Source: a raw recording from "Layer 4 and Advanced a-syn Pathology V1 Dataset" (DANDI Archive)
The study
Alpha-synuclein preformed fibrils, which seed Lewy-like aggregates, were injected into mouse primary visual cortex (V1). Neuronal calcium was then imaged in vivo, in layer 4 at 3-6 months and in other mice at a later stage.

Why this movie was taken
It is one of many recordings, not chosen for its content. It shows live Scnn1a-Cre:GCaMP8s mouse 1159, 3 months after injection; the file does not say whether it got fibrils or was a control. DG is read as drifting gratings; stimulus times are not stored. Two-photon imaging of GCaMP8s, mainly in layer 4 excitatory neurons; it brightens when they fire and does not label aggregates. Left: fluorescence, fixed contrast. Right: same field, dF/F above each pixel's 30th percentile in this clip, 0% black to +61% white; speckle is noise, embossed edges are tissue motion. The clip is 59.6 s of a longer run (raw frames 352-951 of 1500, 10 Hz), 4 averaged per frame, so about 0.4 s each; rigidly aligned, smoothed, shrunk from 512 to 320 px. Fast events are blurred, and bleaching is not corrected. No scale; the picture may be rotated or mirrored.

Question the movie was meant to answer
Which cells in this field change their calcium signal during the visual stimulation run, when, and by how much?

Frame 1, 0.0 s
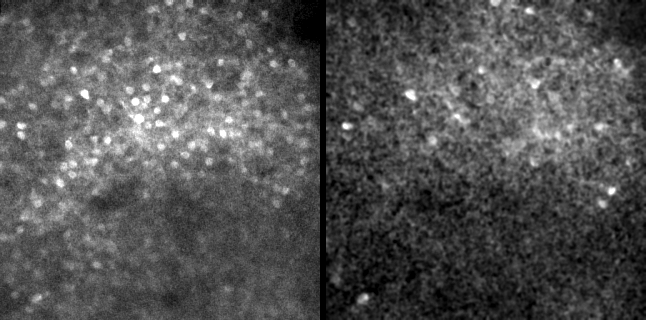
Layer 4 excitatory neurons of mouse V1 are the main cortical targets of visual thalamic axons, and they pass that input to one another and to the upper layers. When a cell fires, calcium enters through voltage-gated channels and binds GCaMP8s. The signal rises quickly but outlasts the spikes, so bursts register better here than single spikes. Drifting gratings should recruit cells according to their preferred orientation, direction and receptive field position, giving sparse, changing groups. The wider study asks whether seeded alpha-synuclein alters this activity, but this mouse's treatment is unknown and aggregates are not labelled.

The labelled somata crowd a broad band across the field and thin out beyond it, probably because the imaging plane leaves the densest part of layer 4 or expression falls. Dark patches are probably vessels or their shadows.

Only a scattered minority of cells is clearly above its own baseline now, including isolated somata on both flanks of the band and one far outside it. The brightest resting cells are mostly not among them, so raw brightness partly reflects expression. The neuropil, a mesh of dendrites and axons, is raised by about a quarter over much of the band against about 13% in the sparse region. That suggests shared input; uncorrected bleaching could add to it, but would not by itself favour the band. Whether a grating is showing is unknown.

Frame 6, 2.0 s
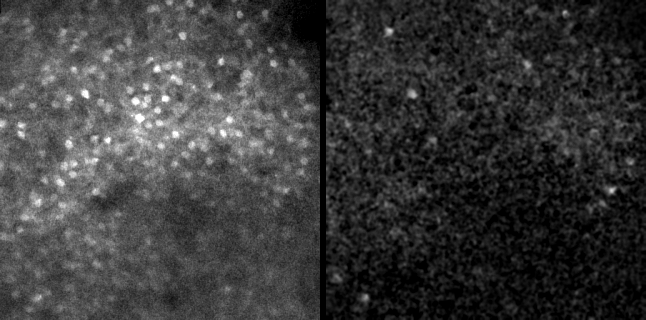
The active group is winding down, with cells leaving on their own schedules. A soma beside the dark, vessel-like patch in the upper band switches on within one 0.4 s step to about 60% above its surroundings, then loses half of that by 1.6 s. That abrupt rise fits a burst of spikes. The slower fall mixes calcium clearance and indicator unbinding with any further firing.

On one flank, two neighbouring somata and a fainter third peak between 0.4 and 1.2 s and dim together by 2.0 s, suggesting shared input or similar tuning, though proximity does not prove connection. On the opposite flank, one cell weakens after 0.0 s but stays raised to 1.6 s, while another is strongest until 0.8 s. The distant soma is fading too. One new cell has just appeared at 2.0 s, so recruitment has not stopped.

The neuropil falls unevenly: in the upper band it drops from about 25% to 17% by 0.8 s, recovers slightly to 1.6 s, then reaches about 10% at 2.0 s. The sparse region makes parallel, mostly smaller swings. A signal that falls and recovers within a second is not bleaching. Less synchronous input is likely; a grating ending is possible but untestable here.

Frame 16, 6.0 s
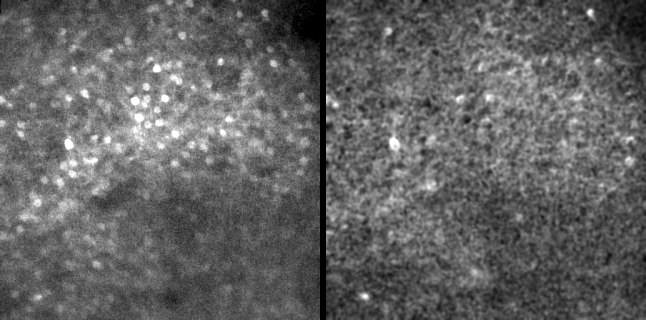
The layer 4 network passes through a lull, then reactivates abruptly and broadly. From 2.8 to 4.8 s most somata and the neuropil sit near baseline, apart from a weak flicker at 4.4 s, so the earlier group has dispersed. The distant soma is an exception: it weakens, then brightens again by 4.0-4.8 s and stays up, so its earlier fade was only a pause.

The neuropil starts to rise at 5.2 s and is much brighter by 6.0 s, more in the labelled band than in the sparse region. One flank soma goes from baseline to at least +61% between those frames and brightens in raw fluorescence too, fitting a strong burst. A few scattered cells join it, including one at the upper edge that was active at 2.0 s.

A new grating could drive this shared input, or arousal or running, which raises visual responses of V1 pyramidal cells in other studies (PMC5030095). Most band somata gain little more signal than the neuropil around them, so many probably stay silent beneath a shared rise of dendritic and axonal calcium. Their contrast against that neuropil does not fall, which argues against a focus shift as the main cause.

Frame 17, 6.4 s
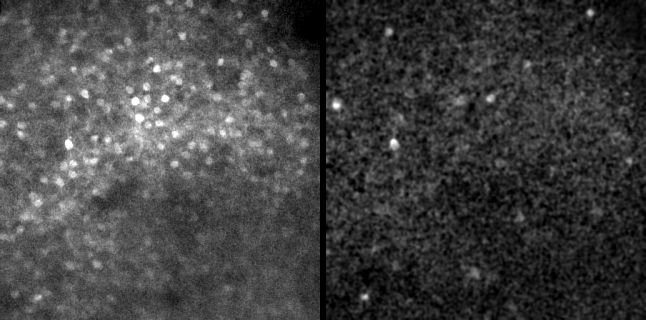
The broad rise falls by more than half within a single 0.4 s step, leaving a sparse set of active layer 4 neurons standing out. Neuropil drops from nearly 30% to about 12% in the labelled band and from about 24% to 9% in the sparse region, while the strong flank soma stays bright. The distant soma and two upper-edge cells also remain active, so the drop is not a uniform loss of signal. A soma at the edge of the field on the same flank brightens as the neuropil falls, fitting fresh or continuing spikes in that cell.

Inside the band, one of two neighbouring responders persists while the other shrinks to a diffuse glow, and several weaker spots disappear. Clearance can account for this speed: jGCaMP8s signals halve in about 0.2 s in fly neurons, and transients are especially rapid in fine axons and dendrites (PMC10060165). A short volley of shared input, reported mainly by neuropil, therefore fits the peak and its fall. The persistent somata are the firmer evidence of spiking in individual cells.

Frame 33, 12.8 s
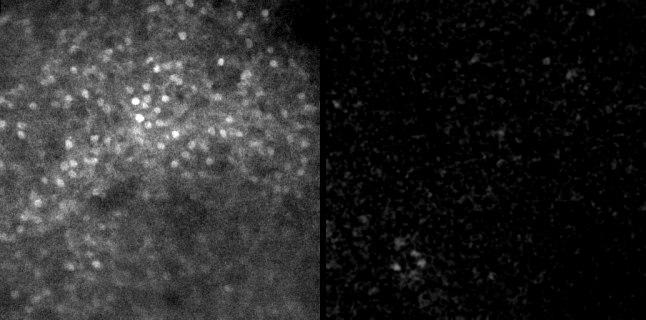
The layer 4 population settles into a deep lull broken by brief shared lifts, while a few cells outside the dense band stay modestly active. The strong flank soma is near baseline by 7.6 s, so its burst ended and calcium cleared within about a second. The distant soma falls silent too. The soma at the field's edge outlasts them, still bright at 7.6 s, then fading slowly, with small rebounds that suggest intermittent firing.

By 8.4 s a small cluster of somata in the sparse region, between the band and the distant soma, rises weakly and is still up at 12.8 s. GCaMP8s decay cannot sustain a signal that long, so the cells probably keep firing, perhaps on shared input. A slow local shift in focus could also raise such a compact group.

Neuropil lifts by about 10% at 8.0 and 10.4 s and 15% at 12.0 s, then returns below baseline by 12.8 s. One upper-edge soma brightens with the later lifts and peaks at 12.4 s, and a soma touching the upper vessel-like patch, distinct from the one active early on, responds at 12.0-12.4 s. So input still arrives in short pulses; its source, grating or arousal, is not recorded.

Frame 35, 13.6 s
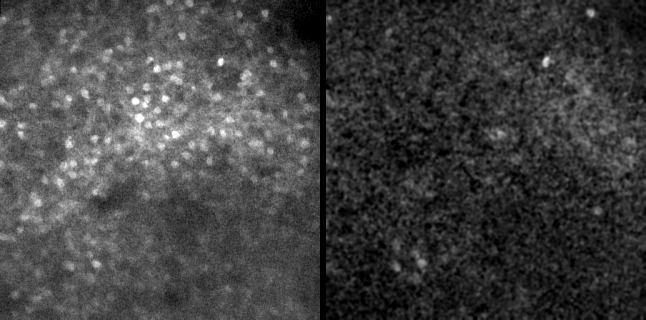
The lull ends as one flank of the layer 4 band receives a new wave of activity, probably shared synaptic input. By 13.2 s the signal has lifted by about 10% across the field, and by 13.6 s the neuropil rise is strongest on the flank beyond the vessel-like patch, at about 20% against 12-14% elsewhere. That regional difference favours neural drive. The contrast of band somata barely changes from the 12.8 s minimum, so that minimum probably was a real pause in shared activity.

The soma touching that patch, which had responded at 12.0-12.4 s, strengthens again between 13.2 and 13.6 s and brightens in raw fluorescence, fitting renewed spikes. It is not the nearby patch-side soma that fired in the clip's first two seconds, which now stays quiet. The upper-edge soma strengthens, and weaker responses appear mid-band and in one sparse-region cell. The small sparse-region cluster stays up throughout, so its activity seems largely independent of this drive. A grating onset or arousal could be responsible.

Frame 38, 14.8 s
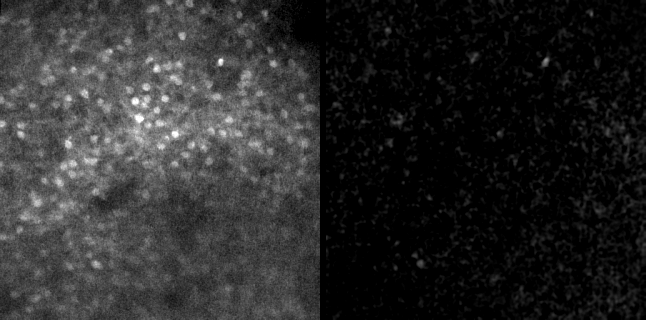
The wave of drive turns into a brief, sparse somatic response, and then the layer 4 population goes quiet. At 14.0 s the flank neuropil is already receding while somata stand out more sharply. The cell touching the vessel-like patch peaks, as do one mid-band cell, a few weaker neighbours and the sparse-region cell. Neuropil leading somata fits synaptic input recruiting a few well-driven cells, whose calcium builds up over successive spikes, though 0.4 s steps cannot establish that order firmly.

By 14.4 s the signal falls across the field, sparse region included, and it reaches baseline over most of it at 14.8 s. Shared input has probably waned. The patch-side soma fades more slowly, as clearing calcium or a few late spikes would produce, and the mid-band cell is nearly at baseline.

The sparse-region cluster also dims, but not as a unit: two members sink over several steps toward baseline while one stays modestly raised. That uneven, gradual decline fits cells tapering their own firing better than a focus shift, which should affect close neighbours together.

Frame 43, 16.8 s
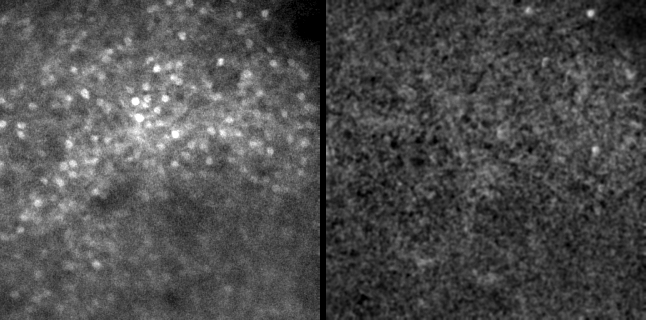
The layer 4 population stays quiet for over a second, then shows a broad surge with only a few strongly responding cells. The patch-side soma fades step by step and is nearly gone by 16.0 s, so its burst has ended and calcium is clearing. Meanwhile a soma beside the other vessel-like patch, on the sparse side of the band, rises at 15.6 s and fades by 16.0 s, probably a brief isolated discharge.

The signal lifts slightly at 16.4 s and to about 17-20% by 16.8 s, across both band and sparse region. Two upper-edge somata now stand out, and so does a flank soma that was already faintly raised at 15.6 s, fitting renewed spiking. Most band somata gain no more signal than the surrounding neuropil, as expected if widespread dendritic and axonal input recruits few cells. Bright silent somata look darker than their surroundings in the ratio view because the same added light is a smaller fraction of their baseline. Their contrast is kept, so a focus change is unlikely; grating onset and arousal remain untested.

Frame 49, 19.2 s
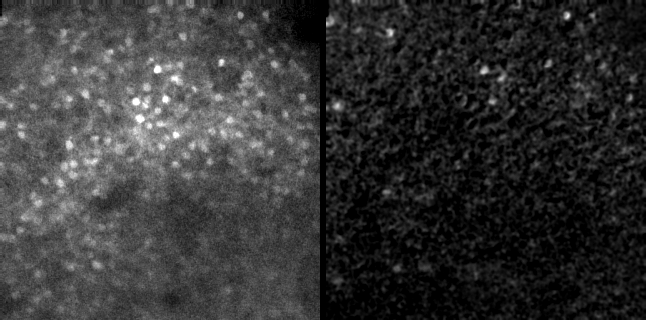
A local group in the middle of the layer 4 band fires as a fresh pulse of input arrives. The 16.8 s surge becomes concentrated over the upper band and one flank by 17.2 s, which favours neural drive over a pure focus change, then recedes by 17.6 s.

At 18.0 s one mid-band soma switches on to at least +61%; by 18.4 s two neighbours join amid a halo of bright neuropil. Raw fluorescence rises in these cells too, fitting spike bursts. Shared thalamic or local recurrent input probably recruits them, perhaps through similar tuning. The first cell fades soonest while its neighbours stay bright at 18.8 s, as staggered firing would produce. Other bright somata in the band appear as dark spots within the halo, as cells that stay silent while neuropil brightens should.

The broad signal then falls by more than half by 19.2 s, sparse region included. Light-dark edges show a slight lateral shift, far smaller than a soma, which cannot account for a field-wide fall; waning input and clearance are more likely. The trio remains visible but weaker, while the patch-touching soma and two upper-edge somata are active, so firing continues in scattered cells.

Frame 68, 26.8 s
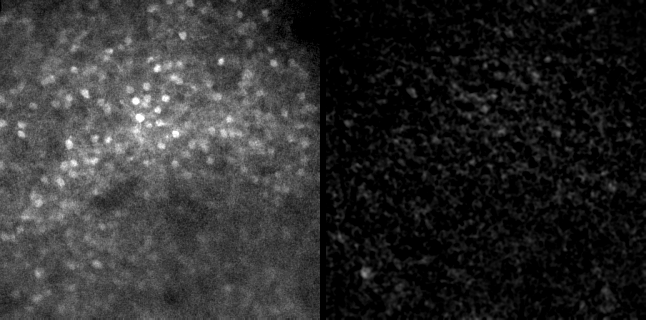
The layer 4 population returns to sparse firing between short shared lifts, with few cells active at once. Neuropil rebounds to about 17% in the upper band at 19.6 s, with one member of the mid-band trio and a neighbouring soma bright, and by 20.4 s only the trio member and a few faint cells remain. At 21.6-22.0 s the signal lifts by about 10% over band and sparse region alike, while most band somata add nothing of their own, fitting weak shared input.

On the band's vessel-patch side, one soma rises at 22.0 s, reaches at least +61% at 22.4-22.8 s while the background is falling, and declines through 24.0 s. It brightens in raw fluorescence too, fitting a spike burst. Around 23.6-24.4 s a different mid-band cell responds weakly.

At 26.0 s a single-step lift of about 15% brings the soma touching the upper vessel-like patch to at least +61% together with an upper-edge soma; both fade by 26.8 s. Outside the dense band, a far sparse-region soma is raised from 21.6 to 24.8 s, while another on the opposite flank waxes and wanes and is clearest at 26.4-26.8 s. Their independent timing favours intermittent firing. No stimulus link can be tested.

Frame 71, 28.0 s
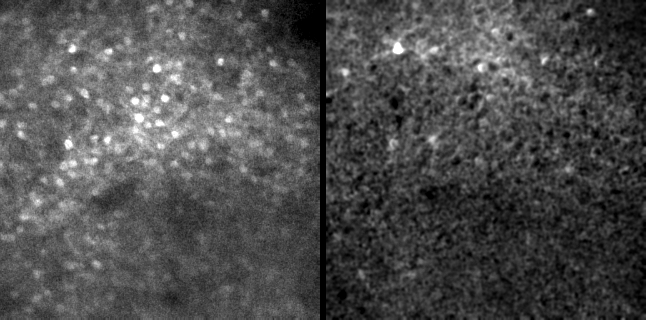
The layer 4 population falls almost silent, then abruptly receives what is probably a new volley of shared input. The sparse-region soma that was clearest at 26.4-26.8 s weakens by 27.2-27.6 s, fitting calcium clearance after its spikes, while band neuropil reaches a minimum at 27.2 s and barely recovers. Between 27.6 and 28.0 s the signal jumps across the field, by nearly 30% in upper-band neuropil but about 13-16% elsewhere. That regional bias points to real input concentrated on the upper band.

One upper-band soma goes from baseline to at least +61% in that single step and brightens strongly in raw fluorescence, fitting a burst. A second upper-band soma, a member of the trio that fired near 18.4 s, also brightens in both views; a few others rise weakly, so recruitment stays selective.

Many bright band somata simultaneously become compact dark spots. They do not lose signal: they gain about as much as the neuropil around them, which is a smaller fraction of their brighter baseline. They are therefore best read as silent neurons beneath active neuropil. Arousal or running could drive the volley as well as a grating, but neither is recorded here.

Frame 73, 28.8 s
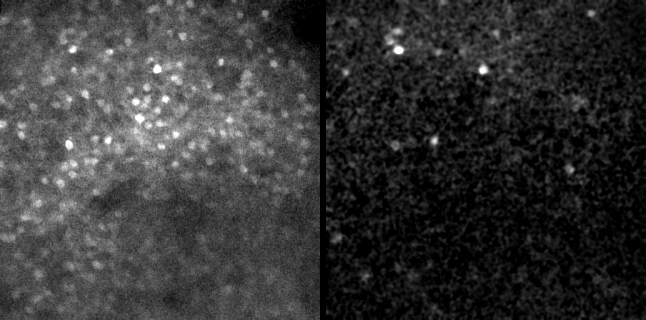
The volley of input fades over two steps and leaves a small set of layer 4 neurons still active. At 28.4 s the neuropil is only slightly lower, lingering longest in the upper band, and by 28.8 s it is down to about 11% there and 4-5% elsewhere. The first upper-band soma stays strongly raised throughout. The second strengthens to at least +61% at 28.4 s and remains bright, so it probably kept firing after the first cell's abrupt onset.

One mid-band soma, the cell that fired near 22.8 s, reaches at least +61% at 28.4 s and stays distinct as the background falls. A nearby cell forms a faint ring, as expected for GCaMP largely excluded from the nucleus. Two weaker neighbours beside the first upper-band soma stand out only at 28.8 s, suggesting late local recruitment, though the falling neuropil could also unmask them.

The dark spots soften at 28.4 s and are mostly lost by 28.8 s, in step with the neuropil, as expected for silent somata once the added signal around them clears. The cells that outlast the neuropil are the ones that fired.

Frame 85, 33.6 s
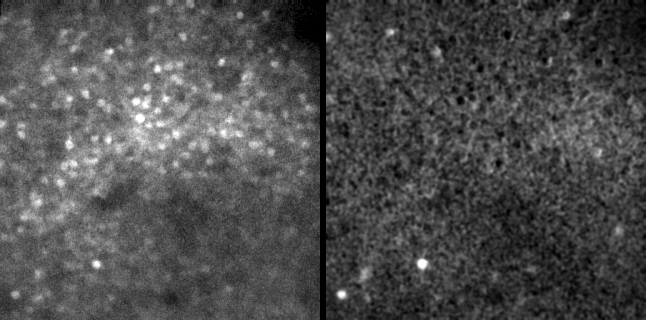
The layer 4 population drops into another deep lull, activity moves to different cells, and then a broad surge returns. The two upper-band somata from the last volley decline separately: the second is faint by 30.0 s, while the first fades through 32.0 s, fitting calcium clearance after unequal firing. A third soma between them appears by 31.2 s and strengthens at 32.8 s, so the local active set turns over.

Outside the dense band, two somata on one flank turn on before the surge. The one nearer the band climbs from about 32.0 s to at least +61% at 32.8 s, as repeated spikes adding calcium faster than it clears would produce. Its partner at the field's edge jumps to at least +61% in one step at 32.4 s, fitting a burst. Both brighten in raw fluorescence and stay high to 33.6 s, so common drive at 33.6 s is not needed to explain them. Another sparse-region cell shows only a weak, brief rise near 32.0 s.

At 33.6 s neuropil lifts by 15-21%, most on one band flank, while many band somata become dark spots, as silent cells do under raised neuropil. Shared input is likely; arousal or running could be its source.

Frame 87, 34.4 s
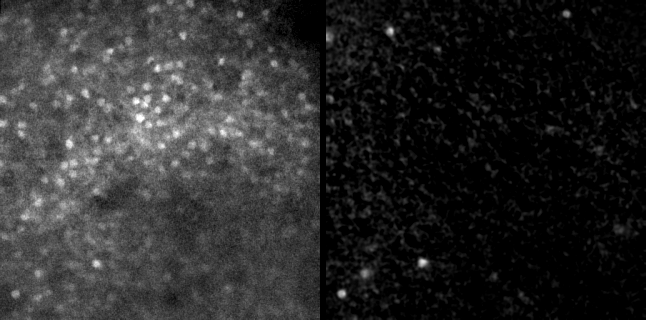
The broad surge ends in layer 4, leaving a few neurons that were mostly active before it or that fire on their own schedule. Neuropil recedes modestly at 34.0 s, lingering on the band flank where it was strongest, then drops to baseline by 34.4 s, sparse region included. The dark spots fade with it, as expected for silent somata when neuropil calcium clears. The drop is quick, but jGCaMP8s reports calcium in fine axons and dendrites with fast decay (PMC10060165), so clearance after a shared volley can account for it.

The two somata outside the band stay bright throughout, supporting their rise as genuine firing; both dip slightly at 34.4 s, as their discharge varies. A third soma between them remains weakly raised and compact, probably through its own low-rate spiking.

One upper-edge soma brightens sharply at 34.0 s, while the surge is already receding, then fades, fitting a brief burst. Another, on the opposite side, stays raised as the background falls.

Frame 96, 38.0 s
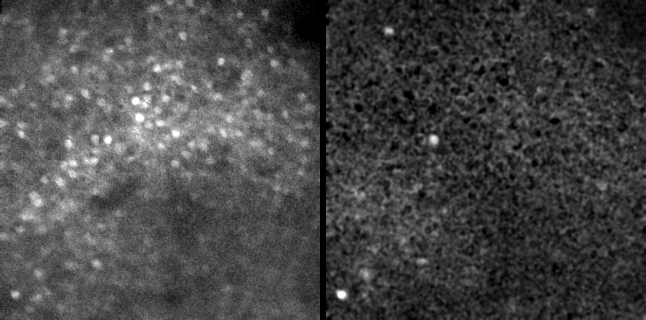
The layer 4 population drops into another near-silence, then enters a broad rise in which very few cells fire strongly. The upper-edge somata fade by 35.6 s, and by 36.0 s band and sparse region are both at or below baseline. Outside the band, the two active cells now part ways: the one nearer the band declines through 37.6 s, as calcium clears or firing tapers, while its partner at the field's edge dips at 36.4 s, then climbs to about 75% above its surroundings by 37.2-37.6 s, which requires renewed spiking.

A faint lift at 36.8 s passes, and the main rise begins at 37.6 s, when one mid-band soma switches on to at least +61%, brightens in raw fluorescence and stays bright, fitting a burst. This is the cell that fired near 22.8 and 28.4 s, so it is recruited repeatedly. At 38.0 s one upper-edge soma fires again as neuropil reaches about 15%. Dark spots then mark many band somata, which gain no more signal than the neuropil around them and so are probably silent. The rise reads as shared input that recruits few cells to fire.

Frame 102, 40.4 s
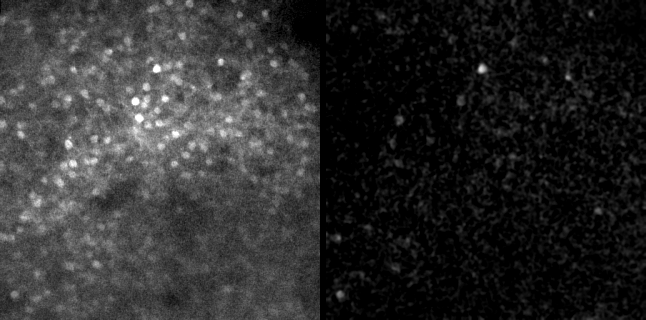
The layer 4 population emerges from one broad rise with a new, staggered set of active cells, then gets a second, briefer lift. At 38.4 s, while neuropil is still raised, one upper-band soma jumps from baseline to at least +61% and brightens in raw fluorescence, fitting a burst; it is the cell that fired near 18.6 and 28.6 s, so its bursts recur about ten seconds apart. An upper-edge soma on the far flank also switches on. The mid-band soma is still bright but is nearly gone by 38.8 s, so its discharge was short.

By 38.8 s the broad signal and dark spots have collapsed, yet the upper-band soma and a sparse-region soma stay raised, supporting real firing. The upper-edge cells fade by 39.6 s, and the field-edge soma declines as its spiking wanes. Streaks at 39.2 s mark a slight tissue shift, much smaller than a soma.

At 40.0 s the field lifts by 12-18%, sparse region included, and is quiet again by 40.4 s, a brief shared pulse. The upper-band soma re-brightens then and stays elevated above its surroundings at 40.4 s, probably through renewed spikes, though the lift inflates its peak.

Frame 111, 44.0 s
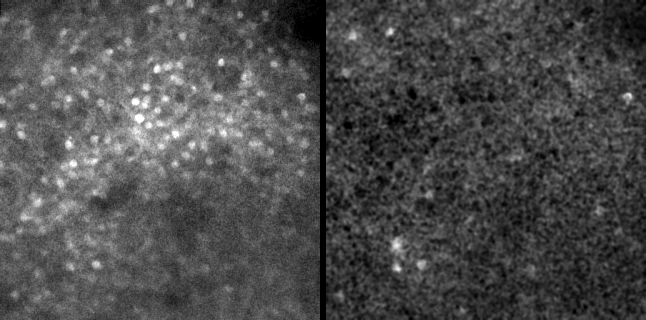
The layer 4 population sinks into another near-silence, then a small local group outside the dense band starts firing before a broad rise arrives. The upper-band soma fades from 40.8 s and is lost by 42.4 s, fitting calcium clearance after its last burst, and the field-edge soma also dims. At 42.4 s one cell beside the upper vessel-like patch brightens weakly with a diffuse surround, then mostly subsides.

By 43.2 s two neighbouring somata on the sparse flank rise within a faint halo, while most of the band stays near baseline. Both are stronger at 44.0 s and a third, raised since 43.6 s, accompanies them. These are the cells of the cluster that was active from 8.4 s, so they fire together a second time. Shared local input would explain this early, clustered onset.

At 44.0 s neuropil lifts by 13-17% across band and sparse region, and two upper-edge somata and one on the opposite flank stand out. Dark spots mark parts of the band again, fitting somata that stay silent while their neuropil brightens. The compact cells remain the better evidence of spiking.

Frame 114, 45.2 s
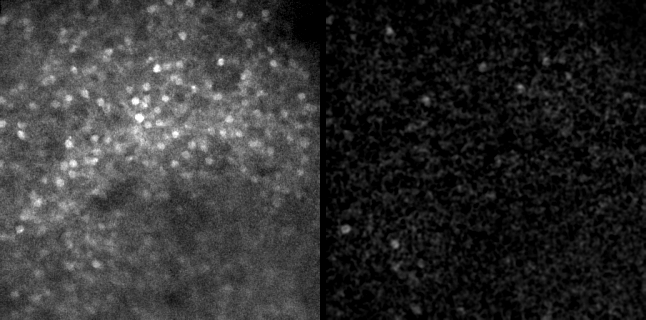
The layer 4 population loses its broad elevation and returns to sparse firing as separate cells switch on and off. The signal is still raised at 44.4 s, then falls first in the sparse region at 44.8 s while upper-band neuropil lingers near 9%, and nears baseline everywhere by 45.2 s. That regional lag favours band input over a field-wide optical change. The dark spots fade with the neuropil, as they should over silent somata.

The clustered trio decays unevenly: two members weaken by 44.4 s, while the first stays bright and then fades more slowly, probably after firing longest. One upper-edge soma strengthens at 44.4 s and declines gradually; its neighbour and the opposite-flank soma fade sooner. A cell beside the upper vessel-like patch appears at 44.4 s and weakens by 44.8 s, fitting a short burst.

At 45.2 s, a soma at the band's edge near the trio brightens in raw fluorescence too, despite the falling background, so fresh spiking is likely. Several weaker band somata also stand out, though the loss of surrounding neuropil signal could unmask them.

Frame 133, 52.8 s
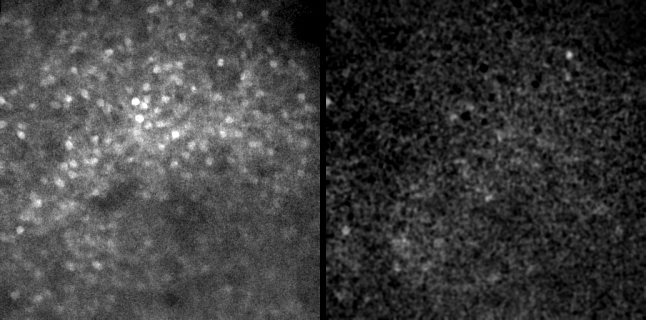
The layer 4 population passes through two deep lulls separated by a weak lift, with firing carried mainly by a few cells outside the dense band. The band-edge soma stays raised at 46.4-46.8 s while nearly everything else is quiet, supporting the fresh spiking inferred at 45.2 s. It is near baseline by 47.6 s, then brightens again at 51.6 s, fitting a second, separate burst.

The distant soma that was active in the clip's first seconds returns: it is bright at 47.6 s, reaches at least +61% at 48.4-49.2 s with a fainter neighbour, and has largely faded by 50.4 s. Upper-band neuropil and one soma there also rise at 47.6 s. A stronger lift of nearly 10% at 49.2 s comes with a bright mid-band soma and two weaker band cells, and a soma beyond the vessel-like patch fires at 49.6 s, so modest shared input recruits a few cells.

From 52.0 s the signal climbs stepwise, reaching about 10% at 52.8 s, with the sparse region and lower band raised more than much of the upper band. Bright band somata become dark spots, as silent cells do under rising neuropil. The soma beyond the vessel-like patch stands out compactly again, which fits renewed firing.

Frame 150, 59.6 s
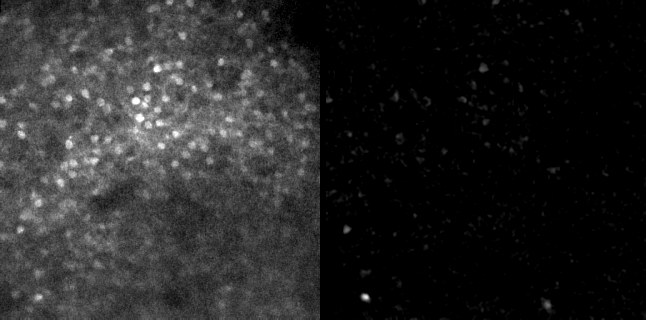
The layer 4 population goes from a broad elevation into near-complete silence, then resumes sparse firing. Neuropil peaks at 13-18% at 53.2-53.6 s and has cleared by 54.8 s, the dark spots fading with it. An upper-edge soma fires at 54.0-54.8 s during this decline, while the one beyond the vessel-like patch weakens, as calcium clearance after a burst would produce. From 55.6 to 56.4 s band and sparse region alike sit about 10% below baseline, the deepest pause of the clip, and almost no cell exceeds its own baseline.

Outside the band, the distant soma turns on again at 56.8 s and stays high through 59.6 s, longer than GCaMP8s decay alone should allow, so it probably keeps firing; another, raised from 57.2 s, remains weaker. At 58.4 s one mid-band soma discharges briefly and is nearly gone by 59.6 s, while an upper-band soma fades more slowly.

The 58.4 s lift covers one side of the field and declines across a soft boundary about a quarter of the field wide, which lies differently in different parts of the field. It is also stronger where labelling is dense, so additive stray light is unlikely. Regional neuropil input fits; a change partway through the scan cannot be excluded.

